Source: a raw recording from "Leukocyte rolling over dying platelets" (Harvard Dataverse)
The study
Leukocytes are perfused over surface-bound platelets, dying or healthy, in flow chambers at different shear rates to assess binding kinetics and interaction strength.

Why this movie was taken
It is the last of eight recordings made in sequence in one 300 µm wide channel, with shear stepped from 100 to 1800 per second; this one, at 1800 per second, starts 37 min after the first. The notes list 100 µg/ml fibrinogen, presumably the coating. "Spread" in the file name is taken to mean spread platelets, probably the healthy condition, but this is not stated. Species, leukocyte subtype and platelet treatment are unknown. Single grey DIC channel, no fluorescent marker; large round cells are inferred to be leukocytes and small surface bodies platelets. Flow is inferred to run bottom to top. 40x objective, 0.324 µm per pixel, field 218 x 166 µm; 301 frames, 1 s apart (0.5 s after the first, 2.2 s after t = 220 s), 0 to 300.5 s. Exposure is 80 ms, so free-flowing cells may appear as streaks, and fast cells may be hard to follow between frames. Flow onset time is unknown. The brighter first frame, whole-field brightness shifts and clipped highlights are artefacts. The recording was not selected for an event.

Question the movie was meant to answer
How do leukocytes interact with the platelet-covered surface at this shear rate, and does this change during the recording?

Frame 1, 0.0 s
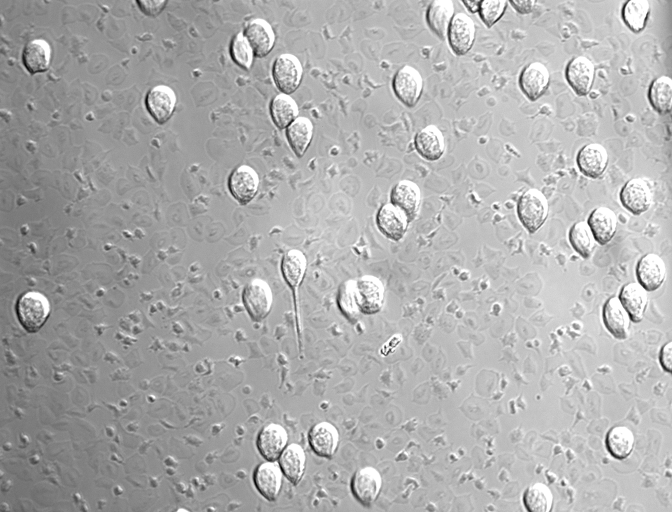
Leukocytes are holding onto a carpet of surface-bound platelets under strong shear, and the drag is pulling them out of round. In other systems, activated platelets display P-selectin, which binds PSGL-1 on leukocytes through fast, force-sensitive bonds that form ahead of the cell and break behind it, so the cell rolls. Activated integrins such as Mac-1 can then arrest it by binding platelet GPIb or fibrinogen. None of these molecules is visible here. The experiment tests whether the bonds hold at 1800 per second, an arterial-range shear well above that of most venules, where leukocytes usually roll.

About 40 leukocytes are attached, singly and in small groups. Most are teardrops tapering toward the inferred upstream side, as expected if a few rear bonds carry the load. One has drawn out a thin tail about 23 µm long, probably a membrane tether, which would lower the force on its anchoring bond; rolling mouse neutrophils elsewhere draw tethers of 2–30 µm (PMC4928115). Beneath them, many platelets are thin, flat discs, some with a central granular mound, while others are spiky or compact, so spreading is well advanced but uneven. Two earlier recordings from this channel, at 100 and 300 per second, show only one to three leukocytes per field, so most of these cells were probably recruited since. One frame cannot separate rolling from firm arrest.

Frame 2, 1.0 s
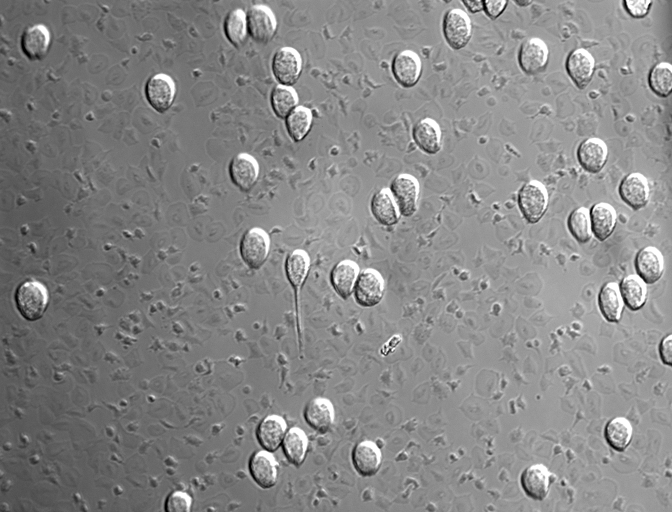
Most leukocytes are rolling, not firmly arrested: bonds are releasing at the rear while others hold. Nearly all shift the same way while the platelets beneath stay put, so the cells are travelling over the carpet, and the direction fits the inferred flow. Most advance about 2-9 µm in what the recording interval suggests is only 0.5 s, roughly 4-18 µm/s. A free cell near the wall at this shear should move at millimetres per second, so adhesion still slows them several hundredfold.

Speeds differ between neighbours. In one touching pair, the trailing cell moves about 7 µm and draws ahead of its partner, which moves about 2 µm. One cell beside the tailed leukocyte advances about 17 µm, probably a brief slip. One teardrop rounds up after a long step, as expected if a loaded rear attachment let go. The tailed cell stays held, its tail neither lengthening nor losing its anchor. Local bond number or platelet activation may set these differences.

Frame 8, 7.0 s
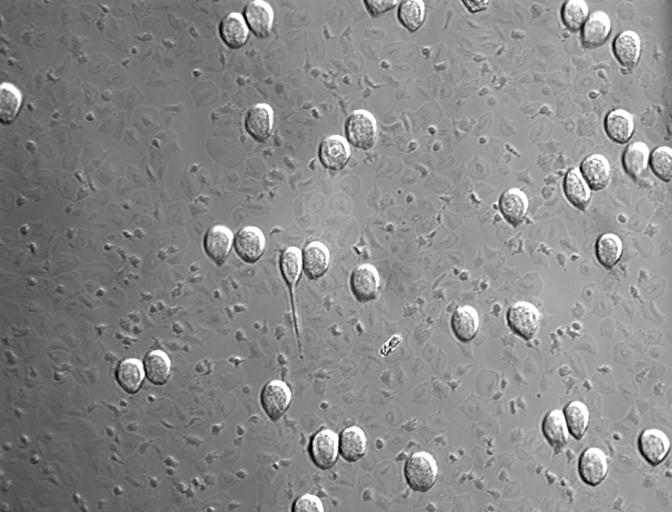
Rolling keeps carrying leukocytes through the field, so this population is in transit rather than firmly adherent. Most cells present at 1.0 s have left downstream and others have rolled in from upstream, yet between 35 and 40 remain; those here now need not have held on in this field since the earlier shear steps.

Motion is uneven. One cell covers about 24-26 µm each second, while another varies from roughly 6 to 20 µm, as expected if bond number fluctuates. Occasional blurred cells are probably slipping or touching down. The platelets stay in place, so the leukocytes' own bonds are yielding before the carpet does.

The tailed leukocyte's anchor holds while a neighbour rolls alongside its tail at about 6-11 µm/s. As the neighbour draws level, the body swings 2-3 µm aside about the fixed tail tip, supporting a distal anchor. Contact or disturbed flow probably pushes it. The body front advances only about 0.7 µm over these 6 s, too little to tell a tail that balances the drag from one that is slowly lengthening.

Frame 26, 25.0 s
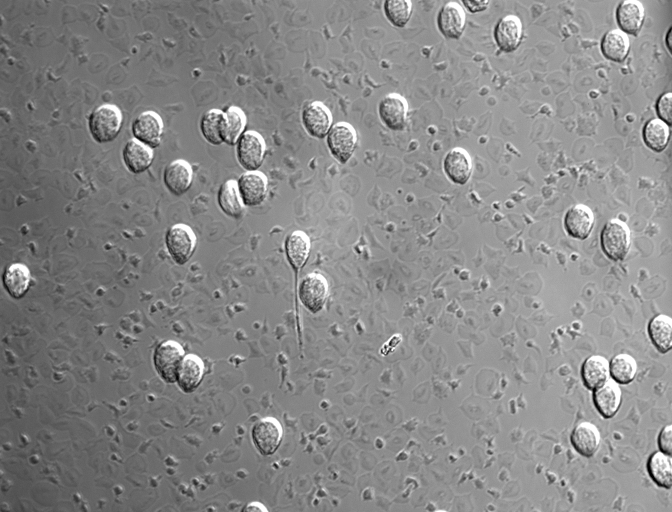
The long-tailed leukocyte is slowly paying out its tail rather than standing still. Its upstream tip stays on the same spot while the body creeps about 5 µm downstream over 18 s, roughly 0.3 µm/s, taking the tail from about 23 to 28 µm. The body becomes broader and the tapered shoulder thins, so probably shoulder material and membrane from surface folds are feeding the tail; its composition cannot be seen. The body also realigns with the flow after its neighbour passes. Several leukocytes roll along or touch it without dislodging the tip, so that anchor is robust.

The other leukocytes keep rolling and turning over. Numbers dip to about 30 mid-interval and return to nearly 40, with many arriving in touching clusters or files. Leukocyte–leukocyte capture through L-selectin and PSGL-1 can produce such groups elsewhere, but flow-driven crowding or uneven arrival could too. Recruitment is uneven here, with no clear shift toward arrest.

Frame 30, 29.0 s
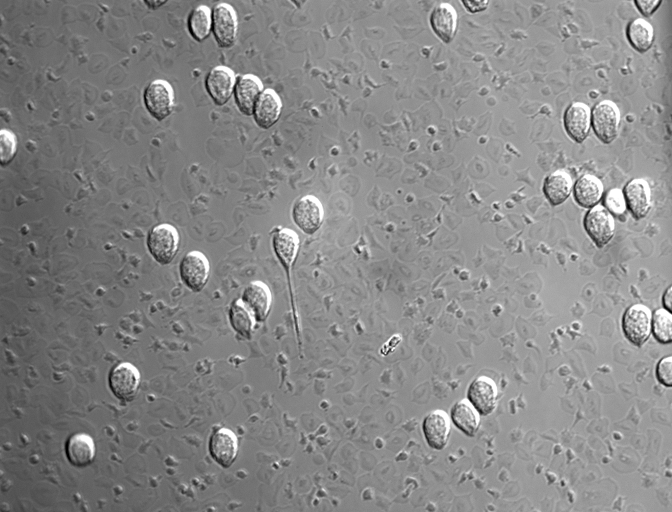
Leukocytes are still rolling, and those travelling in contact slide past one another rather than moving as one unit. In a pair upstream of the held cell, the lead changes twice: one cell advances about 14 µm in a second while its partner makes 4, then the partner jumps about 19 while the first makes 5, and they separate. Each cell's speed is probably set mainly by its own bonds with the platelets, so any leukocyte–leukocyte adhesion here is too weak to couple them. Another leukocyte, rolling at 8–9 µm/s, blurs within a single exposure, then reappears as a sharp teardrop one second later: probably a slip ended by recapture.

The tailed leukocyte keeps its anchor as a neighbour rolls past at a steady 6–7 µm/s. Its body is pushed about 4 µm sideways, as in the earlier passage, but the tail lengthens too little to measure over 4 s, which neither confirms nor rules out continued slow payout. Turnover continues without a shift toward arrest.

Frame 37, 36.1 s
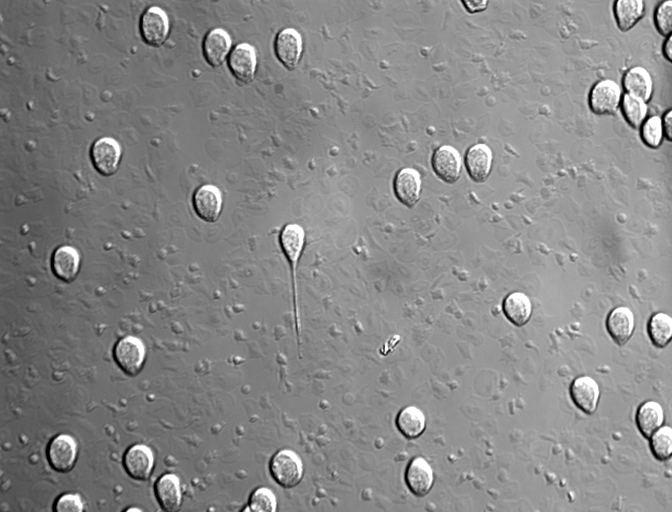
The leukocytes keep rolling, and their uneven steps now look more like chance bond turnover than fixed differences between cells. In a trio followed through the interval, individual speeds swing between about 6 and 19 µm/s and the leader changes, yet all three cover about 75–82 µm in 7 s, averaging near 11 µm/s. Brief gains and losses of bonds probably average out over many platelets.

In a five-cell cluster, a trailing leukocyte catches the cells ahead and overlaps them in projection. A second later the cells have sorted into separate neighbours, so crowding deforms and rearranges them without visibly locking them together.

The tailed leukocyte swings back about 2 µm into line once its neighbour moves ahead. Its anchor holds as the tail gains roughly 2 µm, consistent with continued slow payout. It is not the only held cell: another, cut off by the downstream edge of the field, has kept its place since the start. About 35 leukocytes remain in view, with no shift toward arrest.

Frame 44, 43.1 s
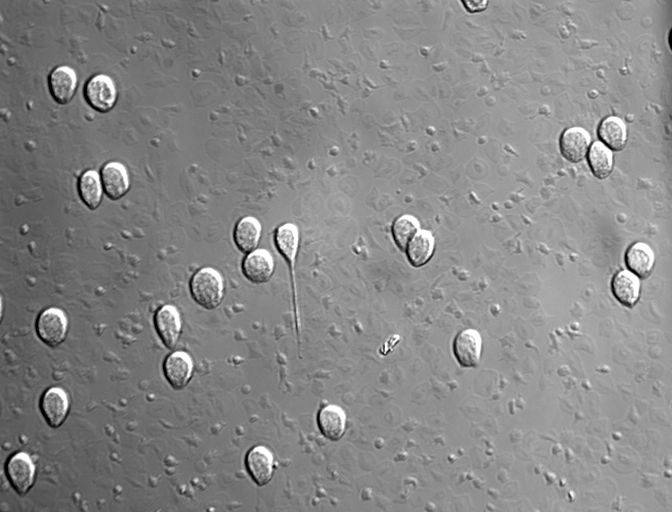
Leukocytes alternate between slips and slow rolling, and some neighbours now make these changes together. A pair to the left of the tailed cell appears to advance about 30–35 µm between 40.1 and 41.1 s, one member drawn into a spindle. It then slows over the next two seconds to roughly 15 and then 8 µm/s, still nearly side by side, as expected if few bonds held during the slip and new ones then braked both cells. This weakens my claim that contacts are too weak to couple cells, though shared flow or a locally sparse platelet patch could also explain it.

The tailed leukocyte's payout has paused: at the earlier 0.3 µm/s its body should have crept about 2 µm, yet its downstream edge barely moves. It swings about 2 µm toward approaching neighbours across a visible gap, favouring disturbed flow over contact here.

Visible leukocytes drop from about 35 to 25, with few replacements entering from upstream. The remaining cells still roll, so delivery probably dipped rather than adhesion.

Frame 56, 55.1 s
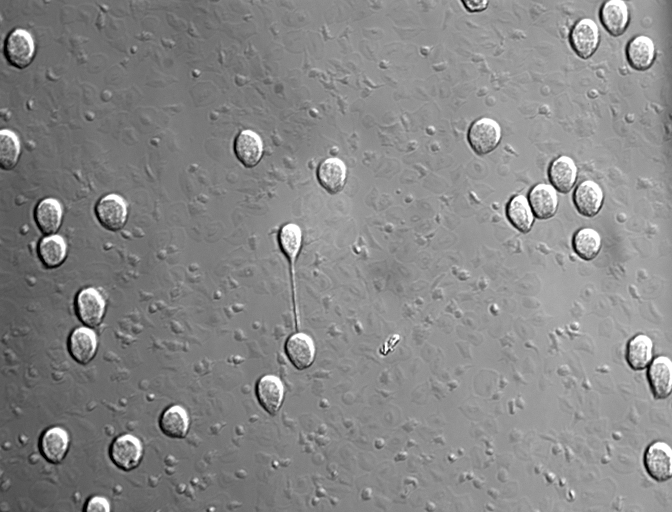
The tailed leukocyte no longer creeps downstream. Its front stays level with the same platelets for 12 s, when 0.3 µm/s would have carried it nearly 4 µm, although its shoulder draws up to 2 µm further into the rounding body. Creep was therefore episodic, perhaps because easily recruited membrane is exhausted or cytoskeletal linkage now resists the drag. Rolling has slowed too: leukocytes that can be followed advance a median of about 8 µm/s, against 10 before 35 s, with fewer long slips. A modest fall in drag could explain both changes, but nothing here measures flow. The body swings about 2 µm back toward the flow line after its neighbours pass. A rolling leukocyte now overlies the anchor; the unmoved body implies that it holds. The other held cell, at the downstream edge, also stays put.

Two leukocytes rolling either side of the tail show that neighbours can differ in how steadily they roll. One keeps to about 6–7 µm/s throughout; the other rises from roughly 7 to 12, then falls to 6 µm/s, probably as bonds are lost and regained. Visible numbers recover modestly from about 25 to nearly 30, supporting a dip in delivery. Rolling remains dominant, with no new sustained arrest evident.

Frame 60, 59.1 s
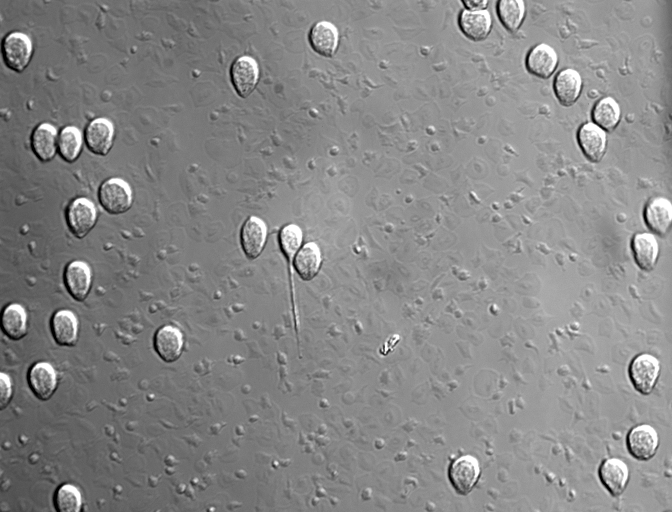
The tailed leukocyte keeps its anchor even after another cell has rolled over it. The overlying cell moves off to expose the tail tip at the same spot, and the body has not advanced, so the bond resists passing contact and the downstream creep remains stopped. The two rolling cells now flank the body, yet it does not swing aside, perhaps because their disturbances partly cancel. One brakes from about 9 to 5 µm/s while the other rises from 11 to 15 µm/s, blurring in one exposure. This suggests new bonds in the first and a slip in the second.

Speed differences can last several seconds. To the left, one large leukocyte covers about 80 µm in 4 s and overtakes a neighbour covering about 26 µm. Chance bond turnover alone may not explain this; ligand density, cell size or local platelets could contribute, so my averaging interpretation does not fit every cell. Visible numbers stay near 30, with no new arrest.

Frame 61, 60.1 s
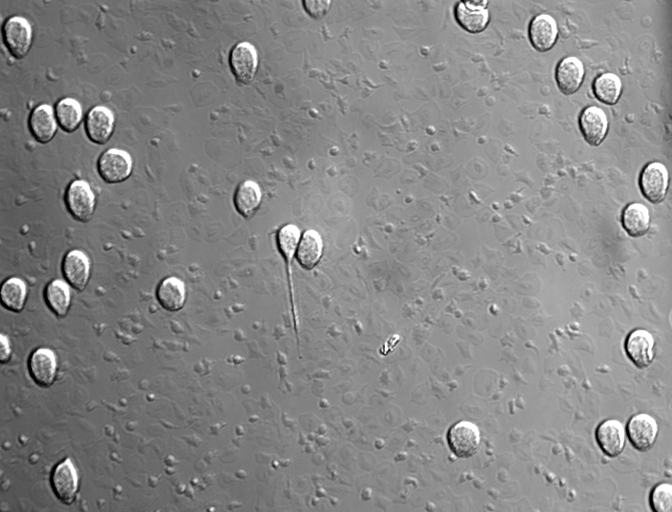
Rolling leukocytes are cycling between loading and releasing their rear attachments, and cell shape follows that cycle within a second. Three teardrops, all well to one side of the tailed cell, advance about 10–13 µm and become rounder or oval, probably elastic recoil after a loaded rear bond broke. To the left, a blunt-ended leukocyte moves about 10 µm yet finishes with a drawn-out rear, as expected if a new bond caught and began taking load. The match is not strict: the faster cell beside the tailed leukocyte covers about 13 µm and still tapers, perhaps because it had already been recaught.

The tailed leukocyte holds its anchor and position. Of its two flankers, one crawls at about 4 µm/s while the other continues near 13 µm/s, so their speed difference persists. At the downstream edge, a rolling cell moves only about 3 µm and overlaps the held one, which probably obstructs it. Numbers stay just under 30, with no new arrest.

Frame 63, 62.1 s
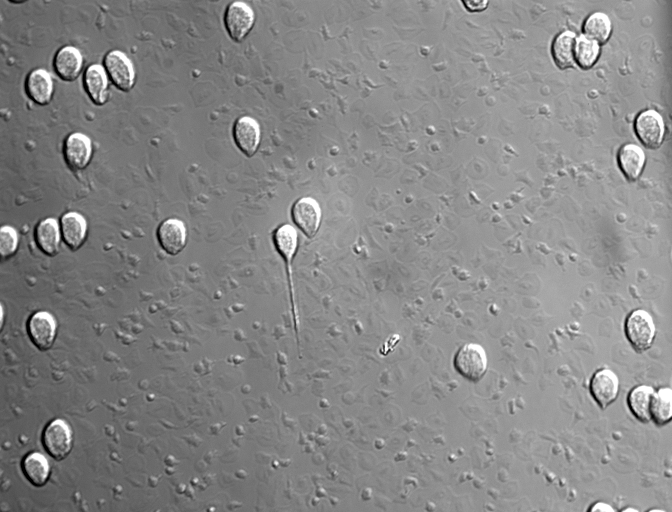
Differences in braking are sorting the rolling leukocytes into contact and then letting them pass one another. The round leukocyte behind the left-hand trio jumps about 21 µm in the first second and overlaps the nearest cell. It then slows to about 10 µm/s and becomes a tapered oval, as expected if a slip ended when new rear bonds took load. It still draws ahead, so contact did not lock the pair. The overtaken cell slows only slightly, and its rear looks folded. Another trio, far to the other side, closes up because two cells at about 10–14 µm/s catch one moving about 4 µm/s, supporting crowding as a source of clusters.

A leukocyte behind the left-hand group passes over a small process that seems to trail from it. The same process lies there before the cell arrives, so it belongs to a fixed platelet and is not a new tether.

The long-tailed leukocyte keeps its anchor and length, drifting about 1 µm into line as its neighbour rolls ahead. The held downstream cell stays after the overlapping roller leaves. No new arrest is evident.

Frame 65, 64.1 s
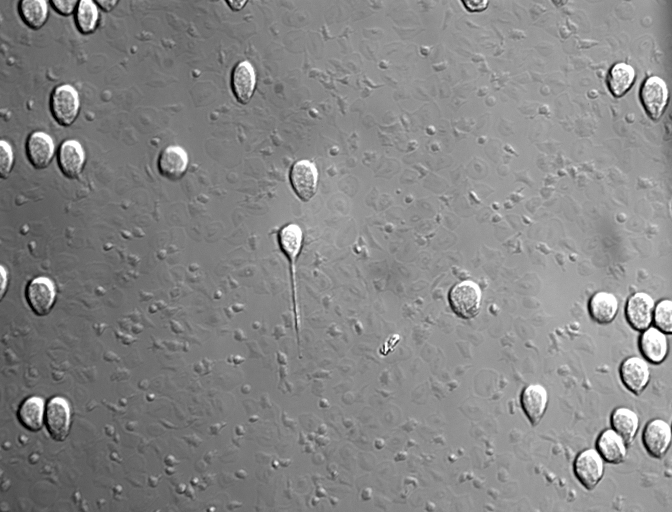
Rolling leukocytes are still exchanging slips for braking, and much of that exchange happens within a second. A cell that entered from upstream probably slips about 30 µm, yet ends as a sharp teardrop, as expected if new rear bonds caught it. The large round cell ahead of it slows from about 14 to 6 µm/s. To the left, a tapered leukocyte keeps to 11–13 µm/s but becomes round, suggesting rear release and recoil. Two side-by-side pairs also change leader, so contact did not lock them.

A second leukocyte now crosses the platelet process on the left and briefly seems to trail it. The process stays where it was as the previous cell rolls about 15 µm on, so neither cell carries it away. Whether that platelet briefly grips passing cells cannot be told.

The tailed leukocyte keeps its anchor and swings about 1.5 µm further into line as its neighbour leaves. Arrivals balance departures near 30 cells, with no new arrest.

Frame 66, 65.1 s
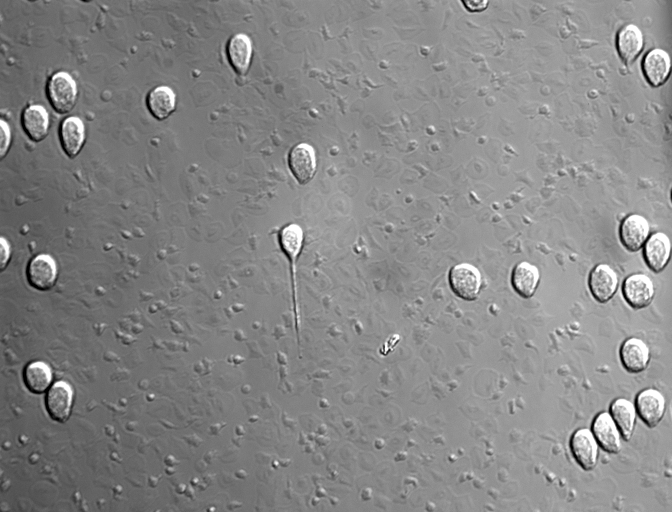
A sharply tapered shape seems to mark a leukocyte loading a few rear bonds, not one firmly held. The teardrop that had been caught after its last slip is the likeliest match for a cell now about 40 µm further on and rounder, beside the large round cell, which moves only 6 µm. Freed near the wall, it would cover that distance in tens of milliseconds, so brief detachment and recapture could explain the jump. To the left, a round leukocyte advances about 20 µm and ends tapered, probably also recaught.

Slips are breaking up one cluster: two members pull ahead by roughly 20–35 µm (identities uncertain), while others make 6–8 µm. Upstream, four leukocytes crowd into a slanting row because one, freshly tapered, moves only about 2 µm, as expected of a braked cell.

The long-tailed leukocyte and the downstream held cell stay put. Numbers fall from about 31 to 27 as cells exit downstream without upstream replacement, with no new arrest.

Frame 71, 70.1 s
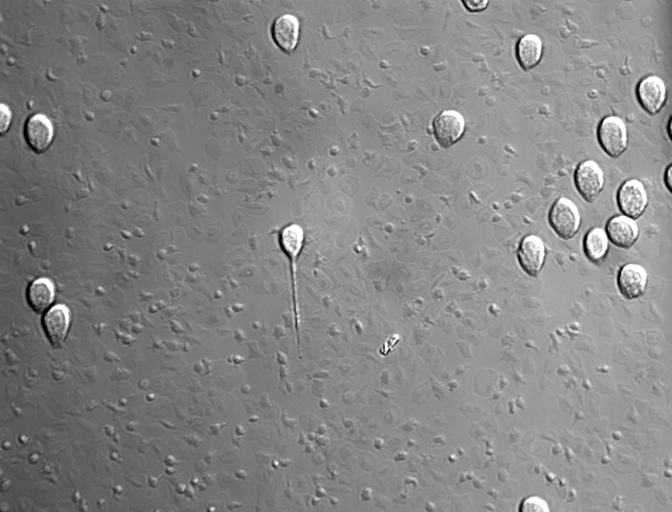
The braked leukocytes upstream have broken free, so the slanting row was a temporary hold rather than the start of arrest. Its three rearmost cells creep at about 6–12 µm/s and crowd until they overlap, then jump roughly 20 µm almost together, passing slower neighbours. The next second they spread apart, covering about 13–23 µm. Brief mechanical coupling is possible, but disturbed flow or a sparse platelet patch could also release them together. After the jump, the last cell draws out a short tail, then moves another 19 µm and regains an oval shape, as expected when a loaded rear bond catches, then fails.

Elsewhere, the large round leukocyte slips about 19 µm in a second and slows to 5 µm/s, while a touching pair on the left averages a steady 5 µm/s.

The long-tailed cell and downstream held cell stay put. Numbers fall from 27 to about 20, with almost none entering from upstream, again indicating reduced delivery. No new arrest is evident.

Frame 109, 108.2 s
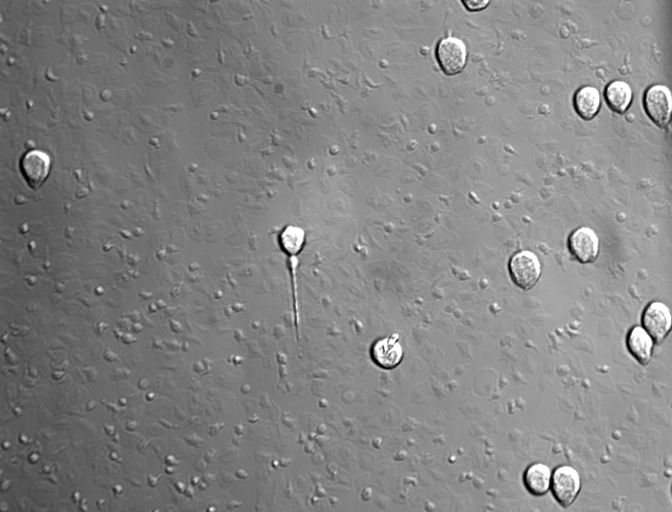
The long-tailed leukocyte is remodelling its attachment without moving its anchor or front. Both stay within about 0.5 µm for 38 s, but from about 80 s its smooth shoulder narrows into a neck with a swelling behind it, which grows into a distinct bead by 108 s as the body becomes blunter. The bead is probably cytoplasm squeezed into the tail by membrane tension or cortical contraction; partial retraction of the rear is another possibility. So a stalled front does not mean the rear is inert.

The population in view falls from about 20 cells to 5 near 94 s, then recovers to about 14. Cells that can be followed advance a median of about 8 µm/s, as they did between 43 and 70 s. Unchanged speed across the trough supports reduced delivery, rather than weakened bonds, as its cause. Arrivals are also uneven across the channel: about two-thirds of the rollers now travel in the third of the field along one side, which a uniform loss of platelet adhesiveness would not produce.

Even at this low density leukocytes enter as touching pairs, so crowding alone explains clusters less well; leukocyte–leukocyte capture or paired arrival is also plausible. The downstream held cell stays, with no new sustained arrest evident.

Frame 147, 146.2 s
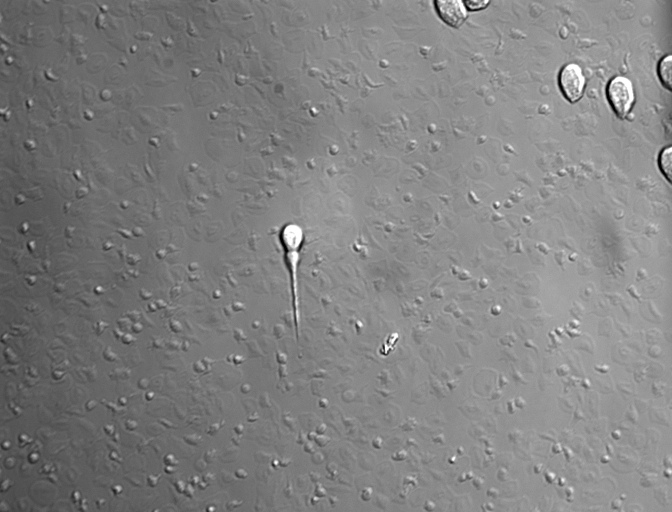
Leukocyte delivery comes in bursts. About 14 cells are in view at the start, a brief peak near 18 comes at 127–130 s, and 7 remain at the end, with no rollers upstream of the long-tailed cell. The likeliest matches still average about 5–14 µm/s as the field empties. Loss through exit without replacement therefore fits better than weakened or strengthened bonds, although failed capture upstream cannot be excluded.

Three touching leukocytes at 127.2 s probably reach the downstream edge together, averaging 11–13 µm/s. Some contacts may therefore last for seconds, but a shared flow path could also keep those cells close.

The long-tailed leukocyte keeps its anchor and length for another 38 s, but its body becomes rounder and the bead behind it broadens into a smooth wedge tapering into the tail. Tension or cortical remodelling probably reshaped it, and the bead was still continuous with the tail rather than pinched off. The downstream held cell stays, with no new sustained arrest.

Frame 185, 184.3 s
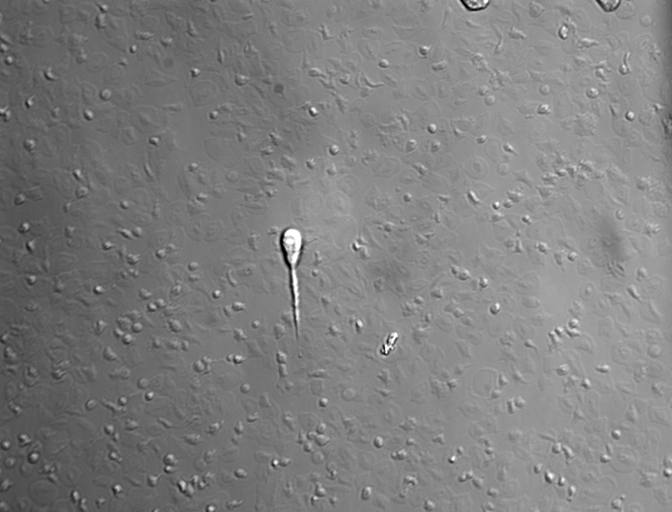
Only one rolling leukocyte remains, at the downstream edge about 40 µm to one side of the still-held cell, because small groups leave without enough replacements. Those that do arrive still roll: the likeliest matches average about 6–10 µm/s, so adhesion is braking them much as before and sparse delivery remains the best explanation. Most keep to one side of the field. The platelets show no obvious loss that would explain the emptying.

Two close pairs follow nearly the same path. In each, one member pulls ahead by roughly 8–9 µm/s versus 6 over about 6 s, but the later pair then keeps a 20 µm gap for 7 s while both average nearly 9 µm/s. Arriving together therefore need not mean adhering; separate bonds with the platelets could explain this.

The long-tailed leukocyte retains its anchor, but its rear wedge merges into a longer, narrower body, mostly by the end, while the tail itself thickens along much of its length. Material is therefore probably passing from the wedge into the tail. The front retreats about 1.5 µm upstream, mostly after 165 s, so creep has slightly reversed. Cortical contraction, or lower drag on a slimmer body, could explain this. No new sustained arrest is evident.

